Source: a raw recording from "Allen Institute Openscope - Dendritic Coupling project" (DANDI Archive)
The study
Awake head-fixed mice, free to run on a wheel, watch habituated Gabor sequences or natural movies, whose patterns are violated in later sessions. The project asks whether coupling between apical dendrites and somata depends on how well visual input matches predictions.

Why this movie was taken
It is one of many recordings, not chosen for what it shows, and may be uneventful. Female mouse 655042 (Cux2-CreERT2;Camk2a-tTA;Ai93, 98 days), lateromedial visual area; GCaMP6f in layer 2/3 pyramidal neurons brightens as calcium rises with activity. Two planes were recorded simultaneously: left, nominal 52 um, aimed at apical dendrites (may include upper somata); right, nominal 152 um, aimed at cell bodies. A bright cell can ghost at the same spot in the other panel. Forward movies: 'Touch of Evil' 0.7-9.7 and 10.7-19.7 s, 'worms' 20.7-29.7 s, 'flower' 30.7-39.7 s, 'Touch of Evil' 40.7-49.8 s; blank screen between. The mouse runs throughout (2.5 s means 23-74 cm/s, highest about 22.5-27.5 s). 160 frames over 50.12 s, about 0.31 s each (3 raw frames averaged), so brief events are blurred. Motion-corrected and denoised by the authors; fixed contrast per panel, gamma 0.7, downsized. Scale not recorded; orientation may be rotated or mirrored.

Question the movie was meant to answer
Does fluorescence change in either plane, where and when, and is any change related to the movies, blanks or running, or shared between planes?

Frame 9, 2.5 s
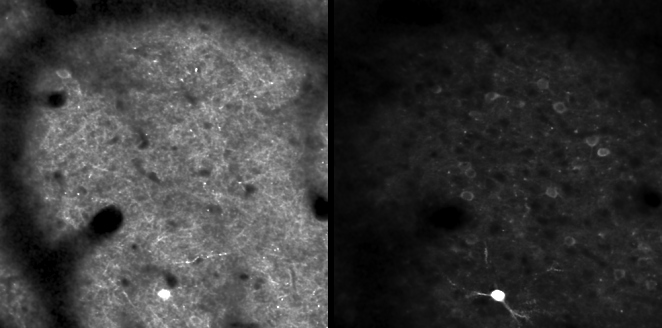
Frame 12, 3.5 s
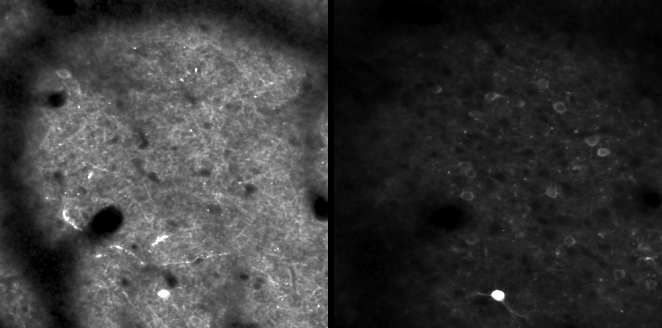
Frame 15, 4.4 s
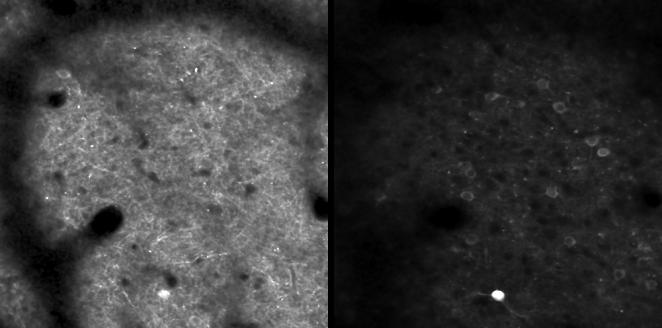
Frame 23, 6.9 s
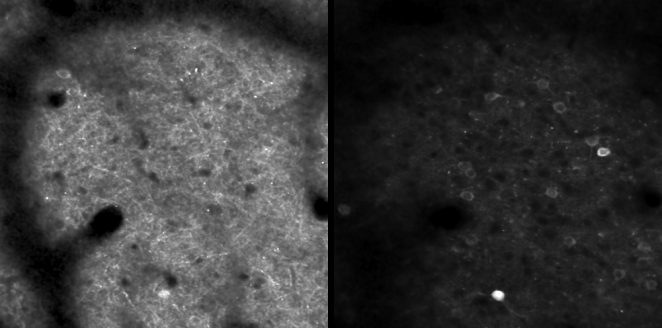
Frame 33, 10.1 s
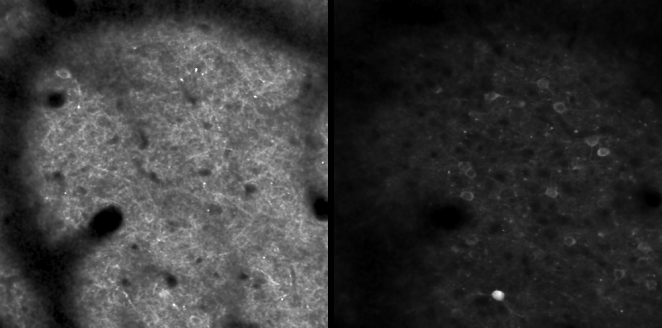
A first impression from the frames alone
The same neuron bursts without, then repeatedly with, nearby shallow dendrites. Frames: at 2.5 s soma and deep dendrites light strongly while the knobbly dendrite and clumps stay dark. At 30.6-30.9, 33.7-34.0, 41.0 and 45.4-45.7 s they join. The 41.0 s burst is no stronger in the deep dendrites than the 2.5 s burst, so a simple burst-size threshold explains this poorly. Knowledge: backpropagation into tufts depends on spike frequency, inhibition and local depolarisation. Inference: coupling may have switched state between 3 and 30 s. Branch ownership is unproven.

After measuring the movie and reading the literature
One big burst skipped the nearby shallow dendrites
A mouse visual-cortex neuron fired five calcium bursts; dendrites about 100 micrometres shallower, probably but not provably its own, lit up with four of them and stayed dark in one, though that one was not the weakest in the neuron's deep dendrites.

What cannot be tested comes first: no z-stack links the shallow branches to the deep neuron, five bursts cannot show a change of state, and 0 of 5 other movies gave a clean second case.

A layer 2/3 neuron in visual area LM, filled with GCaMP6f, fired five calcium bursts in 50 s. Around its position, about 100 um shallower, lie a knobbly dendrite, a clump and a spot. They joined 4 of 5 bursts and missed 1, as the first reader said. Using deep dendrites that never saturate, the missed burst at 2.5 s was 1.5-1.9 times larger than the joined burst at 41.0 s in all six masks, although smaller than the other three. Shallow mean was 15 against 230; the shallow/deep ratio ran 0.04, 0.46, 0.67, 1.20, 0.51. Deep branches keep the same relation to each other throughout; only the shallow ones fall off it at 2.5 s. Focus was stable, ghosting would give the opposite ranking, and three-frame averaging cannot hide a signal lasting two to three averaged frames. Clipping makes the contrast an underestimate.

Ownership is the main doubt. In 4 of 4 joined bursts shallow and deep rise within 0.4 frame of each other, and 0 of 16 pairs of distinct deep cells coincide so completely. No other imaged soma has the pattern. Against this, the middle of the knobbly dendrite lit once alone, at about 15 s, with no deep rise; this is either a local event or another process crossing there. One deep pair in another movie shared 3 of 4 events, with 0.5-1.5 frame offsets, and two joined bursts fall near movie onsets. I give about 0.33 to another neuron.

If it is one cell, back-propagating spikes may have failed to evoke visible calcium in these branches once. That is inferred, and the physiology is known: burst-resistant branches in layer 2/3 slices, trial-to-trial distal failure, and about 40% of somatic events attenuating before the tuft in awake V1 layer 5, mostly small ones (the nearest paper). What is left as new is one in-vivo layer 2/3 example in which a larger burst was missed and a smaller one passed. Spike frequency within 0.3 s bins is unseen and may be the hidden variable.

A lasting switch of coupling is not shown: given one miss in five, it comes first one time in five. Movie identity and running do not separate the bursts. The record reports no such result. The decisive test is every burst of this neuron in the 37,455-frame session at full rate, with a traced stack.

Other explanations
1. Another, unimaged neuron owns the shallow branches and co-fired in 4 of 5 bursts (about 0.33). For: distinct deep cells partly co-burst (3 of 4 events in one pair of rec_15984676, 2 of 4 or 2 of 3 in four other pairs, one of them in this movie); the solo knob event at about 15 s; shallow dendrites at frames 12, 44 and 139 that fire with no burst of this neuron. Against: 0 of 16 pairs coincide fully, and that best pair differs by 0.5-1.5 frames at half-rise, whereas shallow and deep here differ by under 0.4 frame; no candidate soma: ring soma 5/4/23/16/17, deep cell at (122,249) silent at 34.0 s.
2. Burst-size threshold: does not fit, by the single 2.5 against 41.0 s comparison. A spike-frequency threshold hidden within 0.3 s bins is not excluded and is one form of the best explanation.
3. Focus shift at 2.5 s: unlikely (under 0.03).
4. Deep-to-shallow crosstalk: rejected; ghost gain 0.08-0.15, and the deep signal under the clump is 154 at 2.5 s against 96 at 41 s, opposite to the clump.
5. Display, averaging, denoising: three-frame averaging blurs but cannot erase a signal of the later size, since knob signals last 2-3 averaged frames; clipping works against the finding. Denoising could suppress a faint event but passed the one-off shallow events at frame 12. The authors' undenoised data were not available.
6. Movie identity or running: 2.5, 41.0 and 45.4 s share one movie title, and speeds overlap or nearly so. Neither separates them.

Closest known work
Nearest: PMC6974354 (opened in passages), Francioni 2019, awake mouse V1 layer 5. About 40% of somatic events attenuate toward the tuft, mostly small events; coupling independent of visual stimulation and running. Same: deep event without tuft signal. Differs: layer 2/3, LM, and here a larger burst is missed while one smaller burst passes.
PMC8979587 (opened in passages), Landau 2022, mouse layer 2/3 slice: some branches show little or no calcium to single or burst back-propagating spikes without local synaptic input. Closest mechanism; differs: slice, between branches rather than between bursts in vivo.
PMC13050696 (opened in passages), 2026 review: trial-to-trial back-propagation failure at one distal site (Short 2017). Same kind of variability; differs: electrophysiology with evoked spikes.
PMC6821494 (opened in passages), Kerlin 2019, layer 2/3 motor cortex soma plus dendrites: independent dendritic events rare; local modulation during global events possible. I did not see a whole-branch miss in the passages read.
PMC10860604 (opened in passages): discusses context-dependent coupling; different cells.
PMC6740370 (Waters 2003, layer 2/3 tufts): tried, not in the open collection.
Left as new: only the in-vivo layer 2/3 example, 1 missed burst of 5, not ordered by burst size.

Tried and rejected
- Focus or motion shift, crosstalk, saturation, neuropil change: none explains the miss.
- Burst size, peak or sum: does not fit, by one comparison.
- Another imaged soma as owner: none found. Weak pixels in the deep panel near the knob (for example 110,273: 4/44/25/27/33) follow the shallow pattern; reverse crosstalk fits, but a failing distal end of the deep west branch is not excluded.
- My own earlier wordings 'the shallow group never fires alone' and 'co-bursting within one frame' are withdrawn: the middle knob fires alone at about 15 s, and the rec_15984676 pair differs by 0.5-1.5 frames at half-rise.
- The thin beaded shallow process (180-225, 252-262) is slow, rises before the bursts and is not part of the group.
- Re-finding the neuron on days 94 and 100: failed. Shallow partners in five other movies: no clean case; the same search does recover the main-movie case.
- Literature on interneuron or locomotion gating: search limit reached.

